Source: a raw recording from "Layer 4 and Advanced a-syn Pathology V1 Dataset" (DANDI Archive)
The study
Alpha-synuclein preformed fibrils, which seed Lewy-like aggregates, were injected into mouse primary visual cortex (V1). Neuronal calcium was then imaged in vivo, in layer 4 at 3-6 months after injection and, in another mouse line, at an advanced stage.

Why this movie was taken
It is one of many runs collected to follow V1 activity, and was not chosen for what it shows. Live Scnn1a-Cre:GCaMP8s mouse 1419, 3 months after injection; fibrils or control is not stated. The run is labelled DG, read as drifting gratings; stimulus times are not stored. Two-photon imaging of GCaMP8s, mainly in layer 4 excitatory neurons; it brightens when they fire and does not label aggregates. Left: fluorescence. Right: dF/F against each pixel's 30th percentile in this clip, black 0% to white +59%; fine speckle is noise, embossed edges are tissue motion. Raw imaging 10 Hz; four frames averaged, so 0.4 s per movie frame; 150 frames, 0-59.6 s, from the middle of a longer run (raw frames 443-1042 of 1500). Rigidly aligned (largest shift 8 px), smoothed, fixed contrast. Single imaging plane; scale not recorded; view may be rotated or mirrored.

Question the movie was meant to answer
Which labelled neurons change in calcium signal during the visual stimulation run, when, and how much do they do so together?

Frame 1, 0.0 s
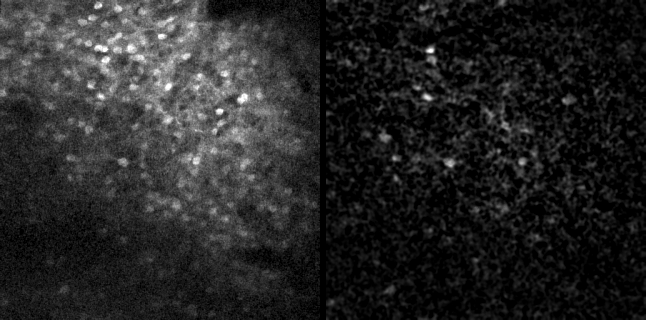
These are layer 4 excitatory neurons in the visual cortex of a live mouse, the main cortical recipients of visual input from the thalamus, which they pass on to one another and up to layer 2/3. When such a cell fires, calcium enters through voltage-gated channels and binds GCaMP8s; the cell then dims as pumps and buffers clear the calcium. In mouse V1 generally, many of these cells prefer particular grating orientations or directions, so a drifting grating should recruit a subset. Alpha-synuclein normally sits at presynaptic terminals, so seeded aggregation could alter transmission and excitability, but this animal's treatment is unknown and aggregates are not labelled.

At this moment the population is mostly quiet with a sparse active minority. Roughly ten compact, soma-sized spots stand above their own baseline, strongest in two cells of the upper part of the labelled band, each with a weaker neighbour; several others scattered below are moderately raised. Many somata that are bright in raw fluorescence show no dF/F rise, so their brightness probably reflects indicator level or steady calcium, not a current burst. Faint thread-like signal among the cells may be active neurites or slight tissue motion. One 0.4 s average cannot say whether the active cells started together or are responding to a grating.

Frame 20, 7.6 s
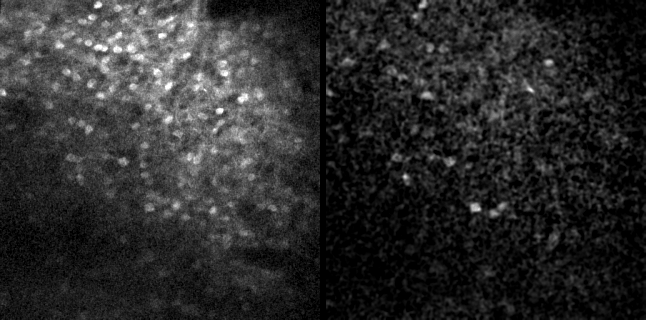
Layer 4 activity passes from one small group of neurons to another while a shared signal rises and falls around them. The cells raised at the start are almost all back near baseline by 1.2 s, and a largely different handful is up at 2.4 s, as expected if each cell fires briefly and GCaMP8s then clears. Some cells stay active or return: one at the upper edge of the labelled band is raised from 2.4 s and only weakens by 7.6 s, probably through repeated firing, while another at the band's inner margin, raised at the start, brightens again at 4.0-4.8 s. Adjacent cells lower in the band are raised together from 5.2 s, perhaps through shared input.

The tissue between somata is dimmest at about 0.8-1.2 s, jumps by about a tenth at 3.6 s, is low again from 4.8 s and jumps once more at 7.6 s, 4.0 s after the first jump. Bright inactive somata keep their contrast and position, so pooled calcium in axons and dendrites explains this better than a focus shift. Two jumps cannot establish a grating rhythm, and no stimulus times are stored.

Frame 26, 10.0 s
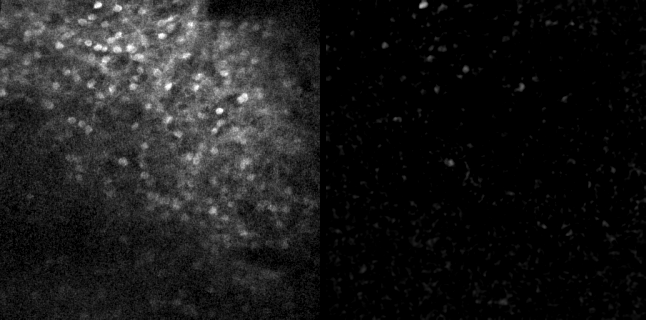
Layer 4 activity now centres on one neuron at the inner, lower margin of the labelled band, and this is a return: the same cell was raised at 0.0 s and again at 4.0-4.8 s. It is moderately raised at 7.6 s, climbs by 8.0 s, stays high through 9.6 s and is faint by 10.0 s. Such a plateau probably reflects a burst of spikes adding calcium faster than it is cleared, followed by clearance once firing slows. A neuron between the flank and the upper edge, also up at 0.0 s, is raised again at 8.0 s. The roughly four-second returns of these two cells hint at a rhythmic drive. A close neighbour of the first joins at 8.8 s and fades by 9.6 s, which shared input or chance could explain. The adjacent cells lower in the band have faded by 8.8 s. The upper-edge cell brightens again and is still raised at 10.0 s.

Signal between somata dips at 8.4 s, surges at 8.8 s, then falls very low by 10.0 s. Inactive somata stay sharp and in place, so the fall fits a real lull in population input better than a focus shift.

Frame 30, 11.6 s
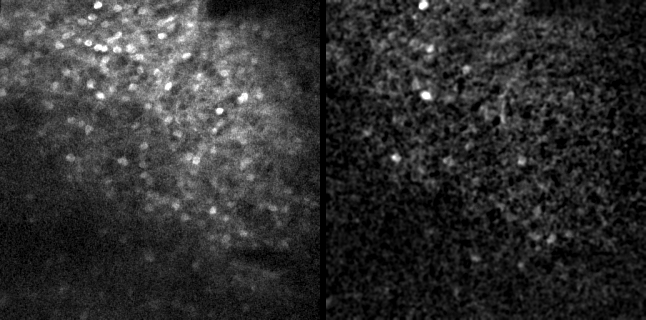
Layer 4 moves from a lull into renewed activity, with neurons joining in sequence rather than all at once. Few cells are raised at 10.4 s. Two near the lower margin rise by 10.8 s, then one at the sparsely labelled flank by 11.2 s, where it stays up. The cell between that one and the upper edge, active earlier at 0.0 and 8.0 s, is only moderately raised at 11.2 s but reaches the top of the display scale by 11.6 s, as a fresh burst of spikes would produce. The upper-edge cell, weak since 10.0 s, jumps again at the same time, so these two distant cells may share a drive, though one coincidence is weak evidence.

Signal between somata climbs at every step from 10.4 s, most strongly in labelled tissue, and peaks at 11.6 s, exactly 4.0 s after the jump at 7.6 s and 8.0 s after that at 3.6 s. Inactive somata keep their contrast, so growing network or thalamic input is the better reading, and a four-second grating cycle becomes plausible. The thread-like signal mid-band is probably a neurite.

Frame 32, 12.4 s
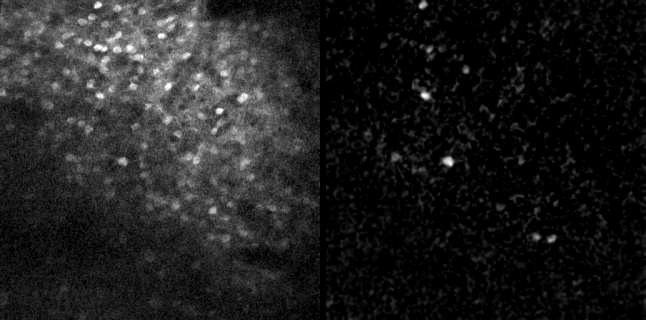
A familiar layer 4 neuron becomes the most active again while the shared signal around it collapses. This inner-margin cell, just inward of the sparse flank cell, is the one that fired at 4.0 and 8.0 s; it is modestly raised at 11.6 s, reaches the top of the display scale by 12.0 s and stays strong at 12.4 s, probably after a rapid burst of spikes. Its return every four seconds or so suggests rhythmic input, slightly later than the shared rise. The flank cell meanwhile fades, so the two overlap without matching in time. The distant pair that rose together at 11.6 s is still raised but declining by 12.4 s, and two close neighbours at the lower margin stay raised.

Signal between somata eases by 12.0 s, then drops abruptly to very little, leaving a few active cells standing out. The thread-like signal disappears too, while inactive somata keep their contrast and position. A brief shared input ending, with calcium cleared within a few tenths of a second, therefore fits better than a focus shift.

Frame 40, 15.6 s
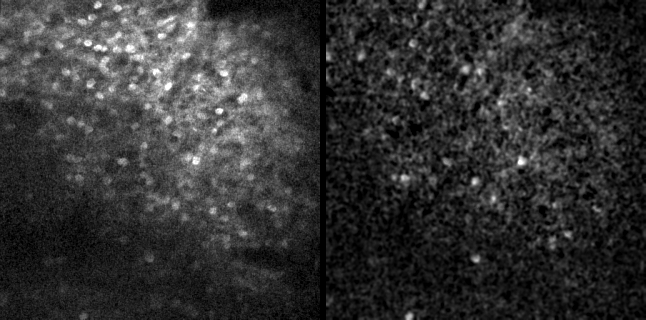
Layer 4 passes through two lulls, then enters its broadest activity of this interval. At 12.8 s almost only the inner-margin cell and one of the distant pair stay clearly raised. The inner-margin cell is weak by 13.6 s, consistent with its firing slowing and calcium being cleared. By then a neuron farther into the band is strongly active, and one of the lower-margin cells has rebounded beside a neighbour; these fade by 14.4 s. The newly active neuron returns at 15.2 s, when a close neighbour overtakes it, so nearby cells again overlap without matching in time.

By 15.6 s a mid-band neuron is strongly raised, as are two sparse cells below the band, while signal between somata jumps by about a tenth across labelled tissue. This is the fourth jump in strict four-second step: 3.6, 7.6, 11.6 and 15.6 s. The mid-band neuron was also raised at 3.6 and 11.6 s. Inactive somata keep their contrast, so movement does not explain it. A visual grating repeating every 4 s is the likeliest drive; a spontaneous run from the same mouse shows no such rhythm.

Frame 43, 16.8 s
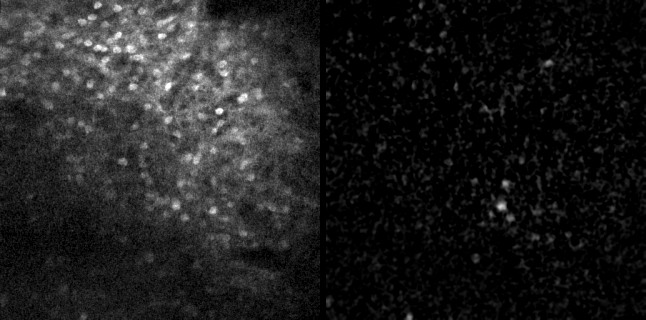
Layer 4's broad activity lasts about a second and gives way to a compact local group as the shared signal collapses again. The mid-band neuron stays strongly raised through 16.0 s, weakens by 16.4 s and is near baseline at 16.8 s, consistent with a burst ending and calcium being cleared. The neuron between the flank and upper edge, active on earlier rises, is raised again at 16.0 s and gone by 16.8 s. As these decline, three close neighbours nearer the lower margin rise: one is already faint at 16.0 s, and all are clearly up by 16.4 s. The central one remains the strongest at 16.8 s while another is already fading. Common or recurrent input could link them, but their different time courses suggest separate spike trains. The two sparse cells below the band also diverge: one is nearly gone, while the other stays active.

Signal between somata remains high at 16.0 s, eases by 16.4 s, then drops abruptly. Inactive somata neither blur nor shift, so the drop probably marks the end of a shared input. Thread-like signals in the band at 16.0-16.4 s are probably dendrites or axons.

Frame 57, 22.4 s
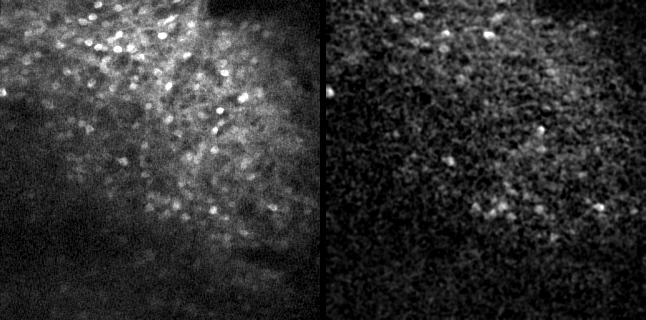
Layer 4 goes from a lull through successive small groups of neurons to broader activity. By 17.6 s the lower-margin trio is down to one weak cell. At 18.8 s two upper-band neurons and several near the lower margin are raised together. The upper pair then weakens, and by 19.6 s a sparse flank cell and the inner-margin cell are strong instead, the inner-margin one for the fifth time at about four-second spacing. The recurrent neuron between flank and upper edge is up at 20.0 s as well. The flank cell is weak by 20.4 s, while the inner-margin cell stays strong, then weakens but remains raised at 22.4 s. One of the upper pair is active again at 22.4 s, alongside upper, mid-band and lower-margin cells.

A mid-band thread at 18.8 s becomes a diffuse local patch at 19.6 s and lingers faintly at 20.4 s, suggesting active neurites or an out-of-focus neuron. Signal between somata rises from 18.0 s, steps up modestly at 19.6 s, four seconds after 15.6 s, is low by 20.8 s and is broad again at 22.4 s. Streaks at 21.6 s show slight movement, but somata are well aligned by 22.4 s, so that rise, off the four-second beat, is probably real input.

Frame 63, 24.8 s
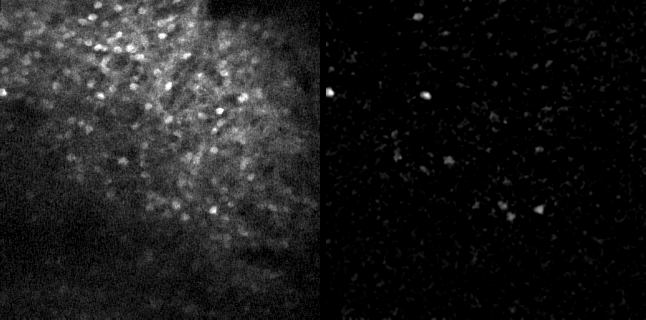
Layer 4 again hands activity between small groups while shared signal persists, then collapses. A lower-margin neuron is strong by 22.8 s and nearly gone by 24.4 s. Two neighbours in the sparse flank appear together at 23.2 s; the stronger holds through 23.6 s, then fades. The recurrent cell between them and the upper band is moderately raised at 23.2 s, reaches the top of the scale at 23.6 s and remains clearly raised at 24.8 s; a cell at the edge of the field is raised throughout. Such long plateaus probably need repeated spikes, since GCaMP8s clears quickly.

A mid-band thread at 23.6-24.0 s gives way to a diffuse patch, as after 18.8 s; this recurrence favours an active neurite. Signal between somata is already high before a small further step at 23.6 s, then thins at 24.4 s and nearly vanishes by 24.8 s while somata stay sharp. The flank and recurrent cells were also raised around 11.6 and 19.6 s. Their timing, and the regular steps every 4.0 s since 3.6 s, favour repeating grating presentations over arousal or focus shifts, although stimulus times are not stored.

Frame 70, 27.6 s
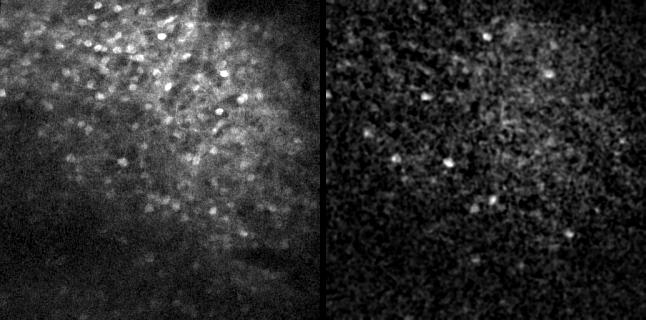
Layer 4 stays in a lull until 26.0 s, then recruits neurons in staggered steps as shared signal returns in two waves. During the lull, the recurrent cell between the flank and the upper band declines steadily from its plateau and is low by 26.8 s, consistent with firing slowing and calcium being cleared. By 26.8 s several upper-band somata, a neighbour of that cell and one at the lower margin are raised together, but most fade by 27.2 s, when a flank cell is the clearest. At 27.6 s the recurrent cell jumps back, and a flank neighbour and the inner-margin cell strengthen with it.

Signal between somata rises through 26.8 s, falls at 27.2 s and surges at 27.6 s, again 4.0 s after the step at 23.6 s. The earlier, smaller wave falls off this beat, so a repeating grating probably explains the second surge but not all activity. Upper-band streaks at 26.4 s show slight movement, yet inactive somata keep their contrast at 27.6 s. One upper-right neuron also brightens sharply in raw fluorescence then, favouring real firing. The mid-band thread reappears too, probably a neurite.

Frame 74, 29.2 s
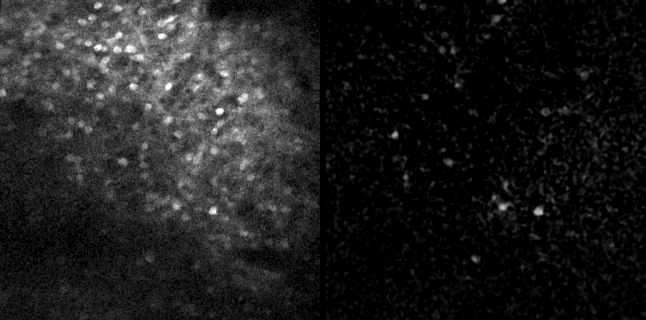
Layer 4 shifts activity from the upper band and flank toward the lower margin, and about a second later the shared signal collapses again. Two upper-band neurons strong at 27.6 s are much weaker by 28.0 s, as expected after brief bursts with fast GCaMP8s clearance. Meanwhile a lower-margin neuron, the inner-margin cell and the recurrent one between the flank and the upper band stay strong or strengthen; the last two were also the prominent cells around 12.0 and 20.0 s. Several close lower-margin neighbours rise at 28.4 s. Another cell there strengthens from 28.8 s and also brightens in raw fluorescence, favouring new firing. The inner-margin cell fades over several steps, as expected when spiking slows and calcium is cleared.

Signal between somata holds through 28.4 s, falls steeply by 28.8 s and nearly vanishes by 29.2 s. The mid-band thread persists to 28.4 s and goes with it, supporting a neuronal process carrying shared activity. Inactive somata keep their contrast and position across the drop, so the end of a shared input is more likely than a focus shift.

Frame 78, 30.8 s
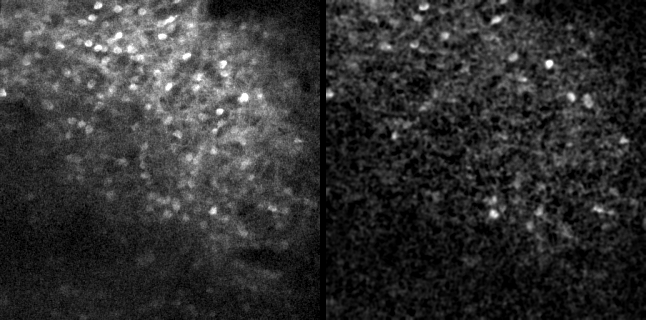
Layer 4 climbs out of its lull over about a second, with single neurons switching on before the shared signal becomes broad. Activity is still sparse at 29.6 s. Two upper-band neurons rise together at 30.0 s and then separate: one fades within a frame or two, while the other builds stepwise to the top of the display scale by 30.8 s, probably because continued spiking adds calcium faster than it is cleared. A flank cell and one at the far edge of the band peak at 30.4 s. Two close neighbours between that edge and the building cell join by 30.8 s. At the lower margin, the neuron strong at 29.2 s stays raised as a nearby one strengthens.

Signal between somata rises through 30.8 s, most in the upper band, consistent with growing shared input. This climb falls between the four-second steps, the last of which was at 27.6 s, so it may be a different phase of the grating cycle, recurrent activity or arousal. Upper-band streaks at 30.0 s show slight movement, but somata keep their contrast. The building cell's sustained rise, also visible in raw fluorescence, is the best evidence of firing.

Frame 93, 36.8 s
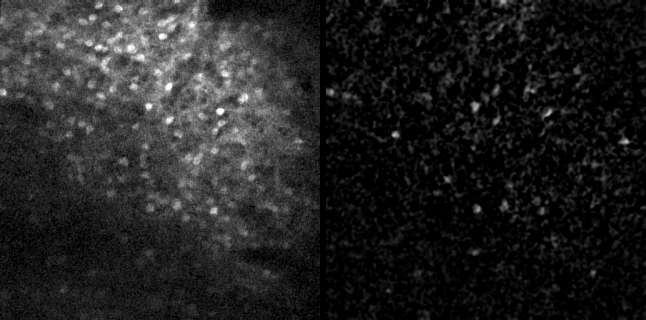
Layer 4 carries two strong shared surges through a run of staggered bursts, ending in another lull. Signal between somata peaks at 31.6 and 35.6 s, each about 16% above baseline and still exactly on the four-second beat. The recurrent cell between flank and upper band fires with both: strong at 31.6-32.0 s, weak by 32.8 s and up again at 36.0 s. The upper-band cell that had been building is weak by 32.0 s, consistent with firing slowing and calcium being cleared. Another upper-band cell holds from 32.8 to 33.6 s and is gone by 34.8 s. A flank cell stays strong through about 33-35 s as one lower-margin neuron gives way to another, so these cells follow other timing.

A branched mid-band thread at 32.0 s suggests neurites. From 34.4 to 36.0 s raw somata blur and streak, so the animal or brain moves and the size of the second surge is unreliable, though its timing fits the rhythm. By 36.8 s the shared signal is low; the flank cell and a new cell in the middle of the band stay modestly raised, while edge-like signals elsewhere probably reflect tissue shift.

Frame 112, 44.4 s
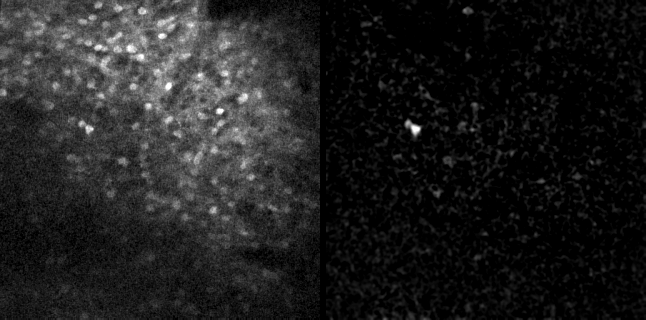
Layer 4 first lights a scattered group together, then a pair of touching sparse-flank neurons becomes dominant and outlasts the shared signal. At 38.8 s about eight widely separated somata, in the upper band, at the inner edge and along the lower margin, are raised at once with little signal between them, one of the clearest coincidences so far. The inner-edge cell has been strong since 37.6 s; it and a lower-margin neighbour are faint by 40.8 s, as calcium clears. The first of the pair is then rising beside another flank neighbour and reaches the top of the display scale by 41.2 s. Its touching partner joins at 42.8 s as that neighbour fades. At 44.4 s the first is still maximal while the partner is already declining. Onsets about 2 s apart suggest separate spike trains, though optical spillover between touching cells could inflate their overlap.

Signal between somata steps up modestly at 39.6 and 43.6 s, on the four-second beat. From about 39 s poorly labelled tissue is raised too, so part may be an imaging-baseline change. The signal collapses by 44.4 s while the pair persists, so their firing does not simply track it.

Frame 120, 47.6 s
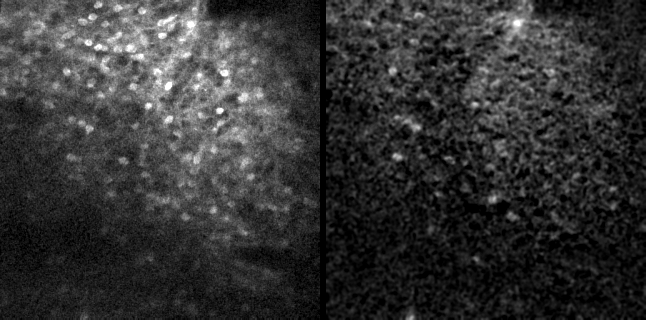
Layer 4 sinks into its deepest lull so far, then recovers abruptly. The touching flank pair is already weaker by 44.8 s, faint at 45.6 s and almost gone by 46.4 s, as expected when firing stops and calcium is cleared. Two adjoining somata farther into the band are moderately raised at 45.6 s and fade over the next two steps, probably a short local burst. At 46.4 s the labelled tissue is about a tenth below its own baseline, more than the poorly labelled tissue, while somata remain sharp and in place; this fits reduced population firing.

Another flank cell is up by 47.2 s, as a dim ring typical of cytosolic GCaMP outside the nucleus, and is stronger at 47.6 s, so its firing probably began before the wider surge. The pair is modestly raised again then, and a cell at the upper edge brightens in raw fluorescence too. Signal between somata jumps by about 15 points at 47.6 s, most in labelled tissue and exactly 4.0 s after 43.6 s, so the probable grating cycle resumes its effect after the lull. Edge-like texture in the upper band shows a slight shift, too small to explain the whole rise.

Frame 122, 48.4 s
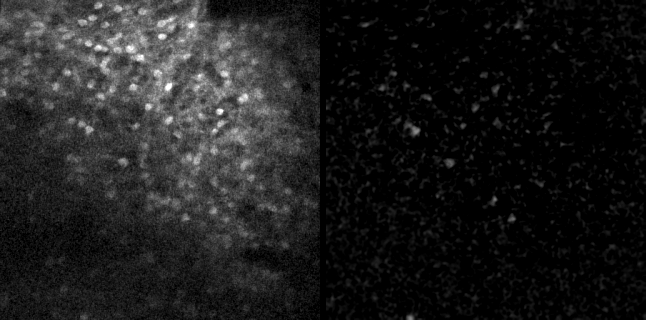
Layer 4's surge lasts only about a second, then collapses to a few active cells. The touching flank pair strengthens by 48.0 s and is still the clearest active group at 48.4 s, so renewed firing in it again outlasts the shared signal. The flank cell that led the surge is faint by 48.0 s and gone by 48.4 s. The recurrent neuron nearer the upper band flares at 48.0 s, just after the four-second step as in most earlier cycles, probably in a short burst. Two lower-margin neighbours stay raised throughout but weaken. The inner-margin cell, another frequent responder to these steps, is weakly raised at 48.0 s and merely stands out at 48.4 s as its surroundings darken.

Signal between somata eases by 48.0 s, then nearly vanishes in one step. Poorly labelled tissue darkens less, in proportion to its weaker labelling, and inactive somata keep their contrast. Shared input ending with fast GCaMP8s clearance therefore explains the drop better than a focus or imaging-baseline shift, though a small shift of the tissue cannot be excluded.

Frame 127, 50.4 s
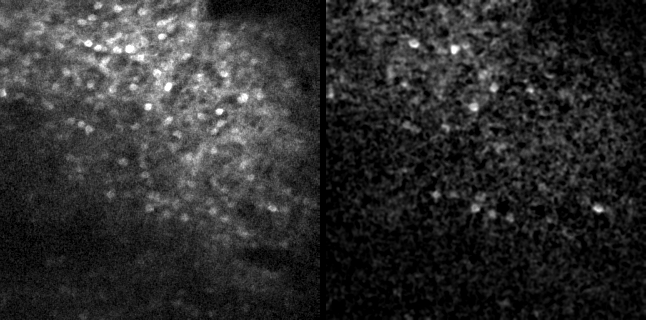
Layer 4 stays nearly silent for over a second, then recruits widely separated neurons almost together. The touching flank pair weakens at 48.8 s, strengthens at 49.2 s and is the clearest activity at 49.6 s before fading, so it probably fired again during the lull. Two lower-margin neurons and one mid-band cell are up by 50.0 s. By 50.4 s two upper-band cells, a mid-band neighbour, a row along the lower margin and a distant cell near the far edge of the band are raised together. Several also brighten in raw fluorescence, favouring real bursts.

Signal between somata flickers up at 49.2 s even in poorly labelled tissue, so part may be an imaging-baseline shift. The rise at 50.4 s is instead concentrated in labelled tissue and accompanies compact somatic bursts, so shared thalamic or recurrent input is more plausible. It comes 2.8 s after the step at 47.6 s, between the four-second steps, so if a grating drives it, these cells respond at another phase of the cycle than the recurrent ones.

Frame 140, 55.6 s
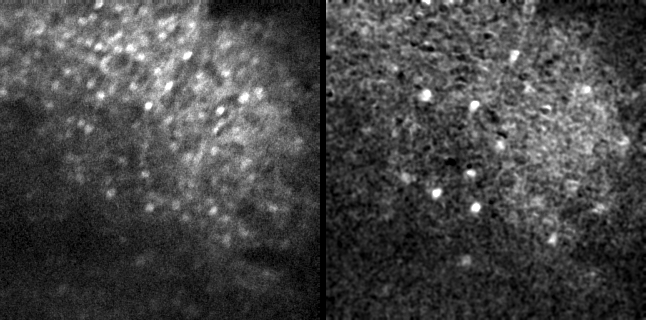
Layer 4 drops back into a lull and then re-engages several of the same neurons in its largest set of simultaneous somatic bursts so far, before shared signal surges across the tissue. The upper-band pair fades by 51.2 s, while a lower-margin neuron peaks and stays strong through 52.4 s; by 52.8 s the population is nearly quiet. By 53.6-54.0 s that neuron, the distant cell near the far edge and a mid-band cell, all active at 50.4-51.2 s, are up again together, and a second far-edge cell and another lower-margin cell repeat by 54.4 s. The repeat comes about 3-4 s later, which favours the same rhythmic input or similar tuning, though two episodes cannot exclude chance.

By 54.4-54.8 s roughly eight to ten separated somata are strongly raised. Their courses then diverge: the far-edge cell declines, both lower-margin neurons stay near the top of the scale, and an upper-band cell builds from 54.0 s, also in raw fluorescence.

Signal between somata steps up at 51.6 s and most strongly at 55.6 s, both on the four-second beat. Raw somata blur from 55.2 s, so movement inflates that last surge; its timing is firmer than its size.

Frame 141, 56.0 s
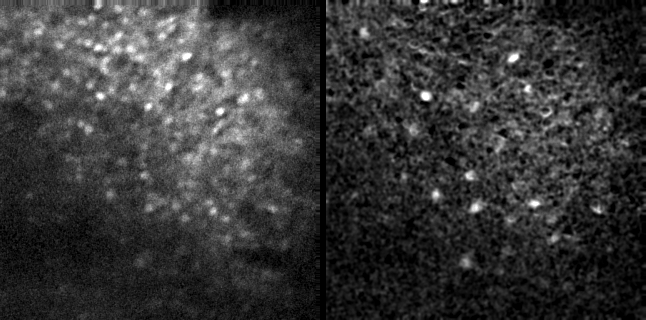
Layer 4's shared signal begins to fall from its peak while separate neurons keep their own time courses. Two upper-band cells remain strongly raised: the recurrent one toward the flank, active with this four-second step as with most others, and one nearer the densely labelled tissue, so continued spiking is likely in both. Several neurons near the lower margin weaken but stay visible, consistent with slower firing and calcium clearance, while another farther along the margin rises. A strong mid-band cell between the upper pair looks reduced to a trace, but the tissue has shifted by several pixels and the cell stays bright in raw fluorescence, so this is not evidence that it stopped firing.

Signal between somata drops by about a third, most in the labelled tissue that surged at 55.6 s, which fits a brief shared input ending. However, one bright soma's raised edge switches from its upper to its lower side, and other somata appear as dark holes. Movement therefore distorts both frames, and the compact cells that persist across them are the safer evidence of firing.

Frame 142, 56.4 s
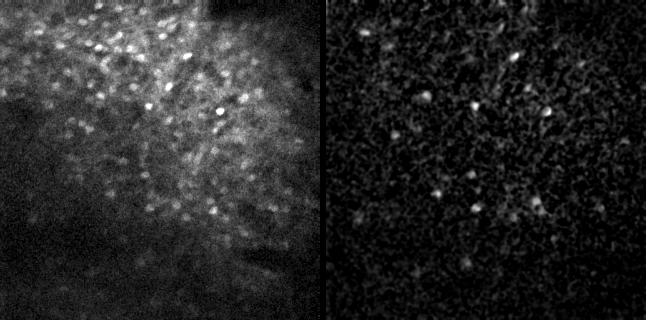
Layer 4 settles into another lull as its shared signal falls, leaving about a dozen separate neurons active. The two upper-band cells decline at different rates: the one nearer the densely labelled tissue stays strong, while the recurrent one toward the flank drops clearly, as expected if its firing slows and calcium is cleared. The mid-band soma between them is bright again in both dF/F and raw fluorescence, mainly because it has moved back into register; it has probably been active since about 53.6 s rather than starting now. The lower-margin neurons mostly weaken but persist.

The bright soma that showed only a raised edge at 56.0 s now fills in and brightens in raw fluorescence, making a real burst more plausible. Its signal is still lopsided, though, and raw somata sharpen generally, so tissue returning to focus may contribute. That return should make cells clearer, not remove their surroundings' signal, so the fall between cells since 55.6 s probably also reflects shared input ending. A faint thread leading from the persistent upper-band cell may be its dendrite, but the link is uncertain.

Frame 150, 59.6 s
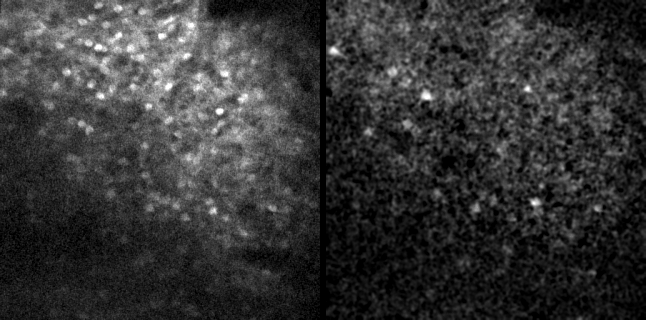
Layer 4 stays in its lull for more than two seconds, with a small lower-margin group outlasting the rest, before broad signal returns. The upper-band cells raised at 56.4 s are weak by 57.6 s. At the lower margin, two adjacent neurons are strong together at 57.6-58.0 s; one then fades while the other holds through 59.2 s and is weaker at 59.6 s, probably through continued spiking that outlasts its neighbour's. The bright soma stays raised to 58.0 s, now evenly filled, and is nearly gone by 59.2 s, which strengthens the case for a real burst.

At 56.8-57.2 s raw somata smear into streaks, so those frames show tissue movement, perhaps the animal moving, and no wider activation is visible at 57.6 s.

By 59.6 s the recurrent neuron between the flank and upper band, near baseline at 59.2 s, reaches the top of the scale. The touching flank pair is modestly raised, and a cell at the field edge appears. Signal between somata jumps by about 15%, most in the upper labelled tissue and exactly 4.0 s after 55.6 s. Somata soften slightly but keep most of their contrast, so another grating-locked input is likelier than a focus shift alone.

